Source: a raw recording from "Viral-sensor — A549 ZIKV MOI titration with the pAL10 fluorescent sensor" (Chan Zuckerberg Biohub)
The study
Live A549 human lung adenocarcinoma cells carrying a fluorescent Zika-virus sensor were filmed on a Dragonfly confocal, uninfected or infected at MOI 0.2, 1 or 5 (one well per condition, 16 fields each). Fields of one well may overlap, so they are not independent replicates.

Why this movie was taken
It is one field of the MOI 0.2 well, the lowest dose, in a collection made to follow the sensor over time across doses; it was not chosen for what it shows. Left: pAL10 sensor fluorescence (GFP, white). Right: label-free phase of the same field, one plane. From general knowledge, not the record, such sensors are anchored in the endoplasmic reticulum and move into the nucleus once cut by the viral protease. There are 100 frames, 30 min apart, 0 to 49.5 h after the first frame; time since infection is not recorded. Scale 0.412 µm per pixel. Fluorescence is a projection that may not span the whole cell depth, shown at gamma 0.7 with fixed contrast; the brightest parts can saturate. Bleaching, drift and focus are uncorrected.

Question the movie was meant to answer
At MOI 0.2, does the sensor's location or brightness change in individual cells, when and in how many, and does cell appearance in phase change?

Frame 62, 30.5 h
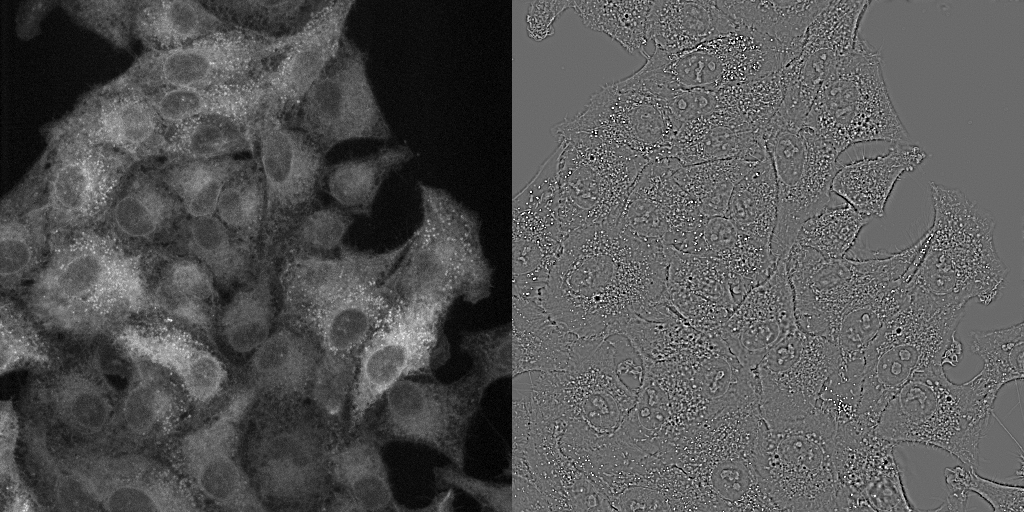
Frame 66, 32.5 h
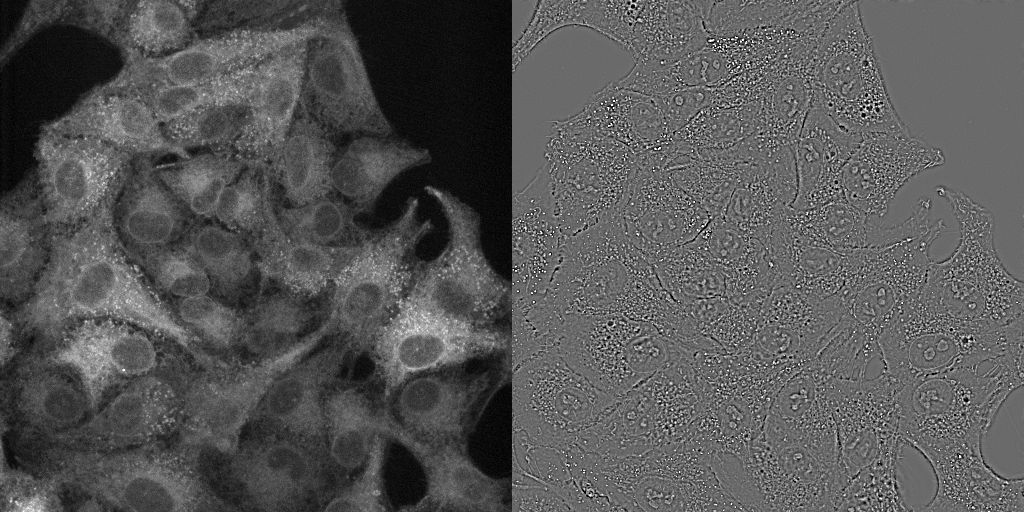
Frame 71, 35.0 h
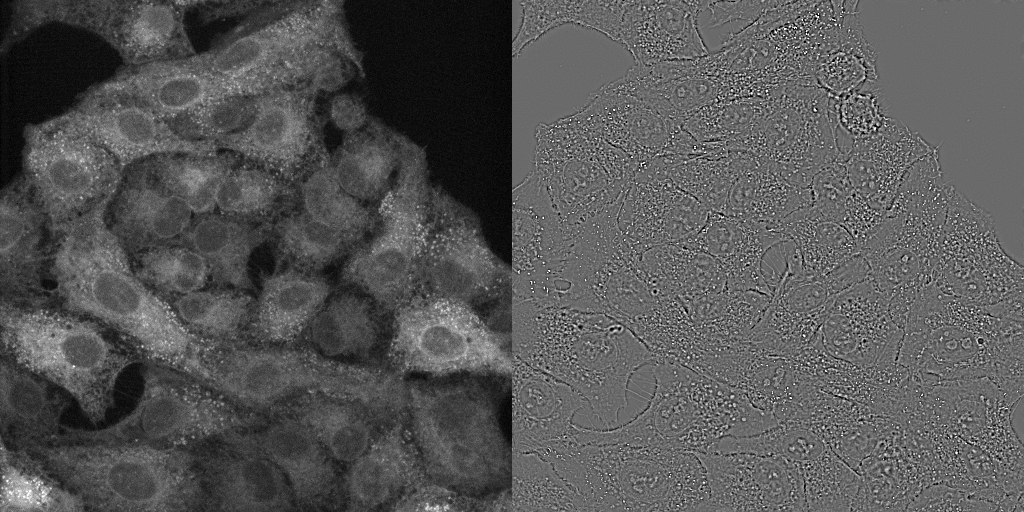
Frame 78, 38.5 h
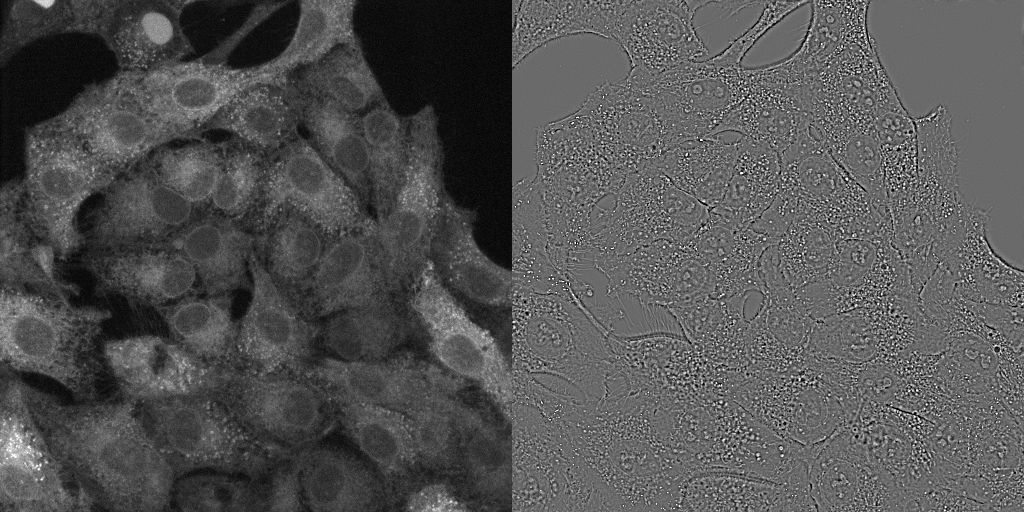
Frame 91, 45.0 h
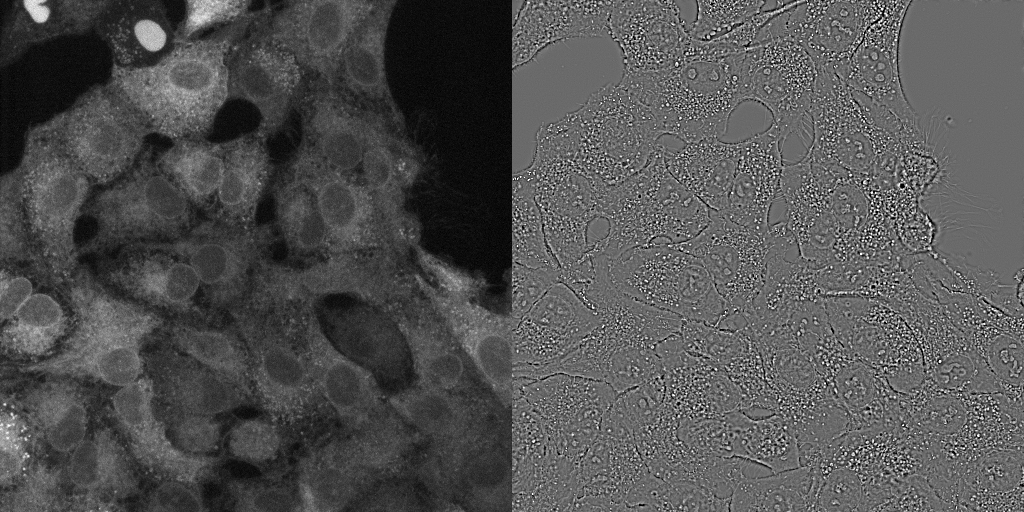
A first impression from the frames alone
One cell passes from uncut to fully nuclear sensor within about 4 h, then holds that state for about 10 h. Seen: its nucleus is about three-quarters as bright as its cytoplasm at 34.5 h, level at 35 h and about three times brighter by 38.5 h. It stays filled to 45 h, while the cytoplasm roughly halves and then dims further. Phase shows no death or mitosis in that interval. Established: GFP freed from an ER tether can enter the nucleus. Inference: once enough viral protease is present, cleavage outpaces new sensor synthesis, giving a switch-like change. The same sheet supplies sensor-poor nuclei for comparison. This is one cell, and total GFP may not be conserved because the projection may miss part of its depth.

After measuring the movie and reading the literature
A Zika sensor fills one nucleus within hours
In one lung cancer cell from a well given a low dose of Zika virus, a fluorescent sensor left the cytoplasm and filled the nucleus over about six hours and stayed there while the cell later shrank, as published sensors of this kind already do.

Untested first: no viral staining, inhibitor or uncleavable sensor exists in this dataset, so the cause is inferred throughout.

One cell near the top border of this MOI 0.2 field converts, 1 of 1 filmed through the change. Until 34.5 h its nucleus is darker than the nearby cytoplasm (N/C 0.5-0.8). They are level near 35.5 h; the ratio is 3.2 at 38.5 h and about 8-11 late in the film. The first reader's sequence is right. Its '4 h' covers only about 60% of the nuclear rise: the fitted midpoint is 37.6 h and the 10-90% rise lasts 6.2 ± 0.5 h. The nucleus stays filled to the end, but not unchanged: from about 46 h the cell retracts with a blebby rim, nuclear area falls by about a third and integrated nuclear signal falls too. Death itself is not seen.

Projection or display is unlikely to have made this. The neighbouring nucleus looks dark in the same frames, the cytoplasm dims as the nucleus brightens, the nucleus is not saturated, and phase shows interphase. Projection can bias the exact ratios. The rough whole-cell signal falls about 25%, somewhat more than the field's 18%, so movement of existing GFP is likely, but conservation is not proven.

Filled nuclei lasting at least 6 detected frames occur in 2 of 3 other infected movies and 0 of 2 uninfected ones. The third infected movie, MOI 0.2, had none. Isolated single-frame detector hits occurred in the uninfected movies. At MOI 1, 13 filled nuclei are present in the last frame and 7 could be traced rising; tracking lost most of them before the start, so speeds cannot be compared between doses.

Release of an anchored sensor by the viral protease, then nuclear import, is the best explanation, about 94%. The added claim of a switch, when cleavage overtakes synthesis, is not supported: logistic, ramp and exponential fits are close, and neither protease nor synthesis was measured.

This is already in print. With a Zika NS4B-NS5-NLS-GFP reporter in A549 cells, nuclear GFP was first seen at 9.5 h and nearly complete at 12.5 h after infection, absent in mock cells and dependent on active protease, and more than half of converted cells died within 16 h (PMC5850402). Nuclear curves for 23 dengue-infected cells exist (PMC9640912). What remains is one measured time course at a low dose. A patch beside the nucleus preceded filling in 3 of 3 cells viewed, but similar brightness occurs in uninfected cells and perinuclear ER gathering is published (PMC10754076, abstract only).

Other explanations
1. Nuclear entry without viral cleavage (stress, dying cell, envelope leak), about 3%. For: the cell contracts from 46 h. Against: filling starts about 11 h earlier, N/C reaches 8-11 (accumulation, not mixing), and no sustained case in 2 uninfected movies, which contain rounded or sick-looking cells.
2. Projection, focus, thinning or saturation, about 1%. Against: in the same frames the neighbouring nucleus stays dark (seen in a check, not measured), cytoplasm falls reciprocally, nuclear core is about 0.6 of full scale. Projection can bias N/C values and the whole-cell total. Shared dips near 43 and 46.5 h in MOI 1 traces look like focus or lamp variation.
3. Mitotic mixing, about 1%. Against: interphase nucleus in phase, 34 to 45 h.
4. New synthesis of nuclear GFP, about 1%. Against: whole-cell total does not rise, but that measure is rough.
5. Within the best explanation, threshold switch versus gradual build-up: not separable here.

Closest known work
PMC5850402 (opened), nearest: A549 cells with an NS4B-NS5-NLS-GFP Zika reporter, filmed live at MOI 10. Nuclear GFP first seen in individual cells at 9.5 h and nearly complete by 12.5 h (other strain 8 to 10 h); none in mock; protease-dead and uncleavable controls; more than half of converted cells died within 16 h. Same: virus, cell line, conversion in hours, persistence, later decline. Differs: dose, construct, 20x imaging; no per-cell intensity curve in the passages read. Left as new: only one cell's measured time course at MOI 0.2 with this sensor.
PMC9640912 (opened): ER-anchored NLS reporter, dengue, U2OS; nuclear curves from 23 infected cells, described as linear, starting about 8 h and half-maximal about 14 h; perinuclear ER signal rises too.
PMC5697845 (opened): dengue NS3-released NLS-Cre; cites Medin 2015 GFP version (not opened).
PMC10754076 (abstract only): flaviviruses gather host ER into a perinuclear replication compartment.

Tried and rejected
First filled-nucleus detector gave false hits in an uninfected movie; a smoothness and 6-frame persistence rule replaced it. It still gave isolated hits in uninfected movies (3 of 10 sampled frames in one, 1 of 10 in the other), none sustained. Its 25 MOI 1 tracks include fragments of the same nuclei, so they are not used as a cell count.
MOI 1 tracing: 9 seeds, 1 failed, 1 began late (N/C 3.2), 7 rise. N/C 1.5 to 3 took 1.5-3 h in those 7, but 6 traces began already above 1.5, so these are lower bounds and use a different cytoplasm measure. Dose dependence of speed therefore cannot be judged.
Field 002000 (MOI 0.2) showed no sustained filled nucleus; a bright border object at its frame 60, and one in the main movie at 14 h, were not identified. MOI 5 was not available. Correction to my first draft: the field median at 35 h is 0.174, so field dimming to 45 h is 18%, not 22%.

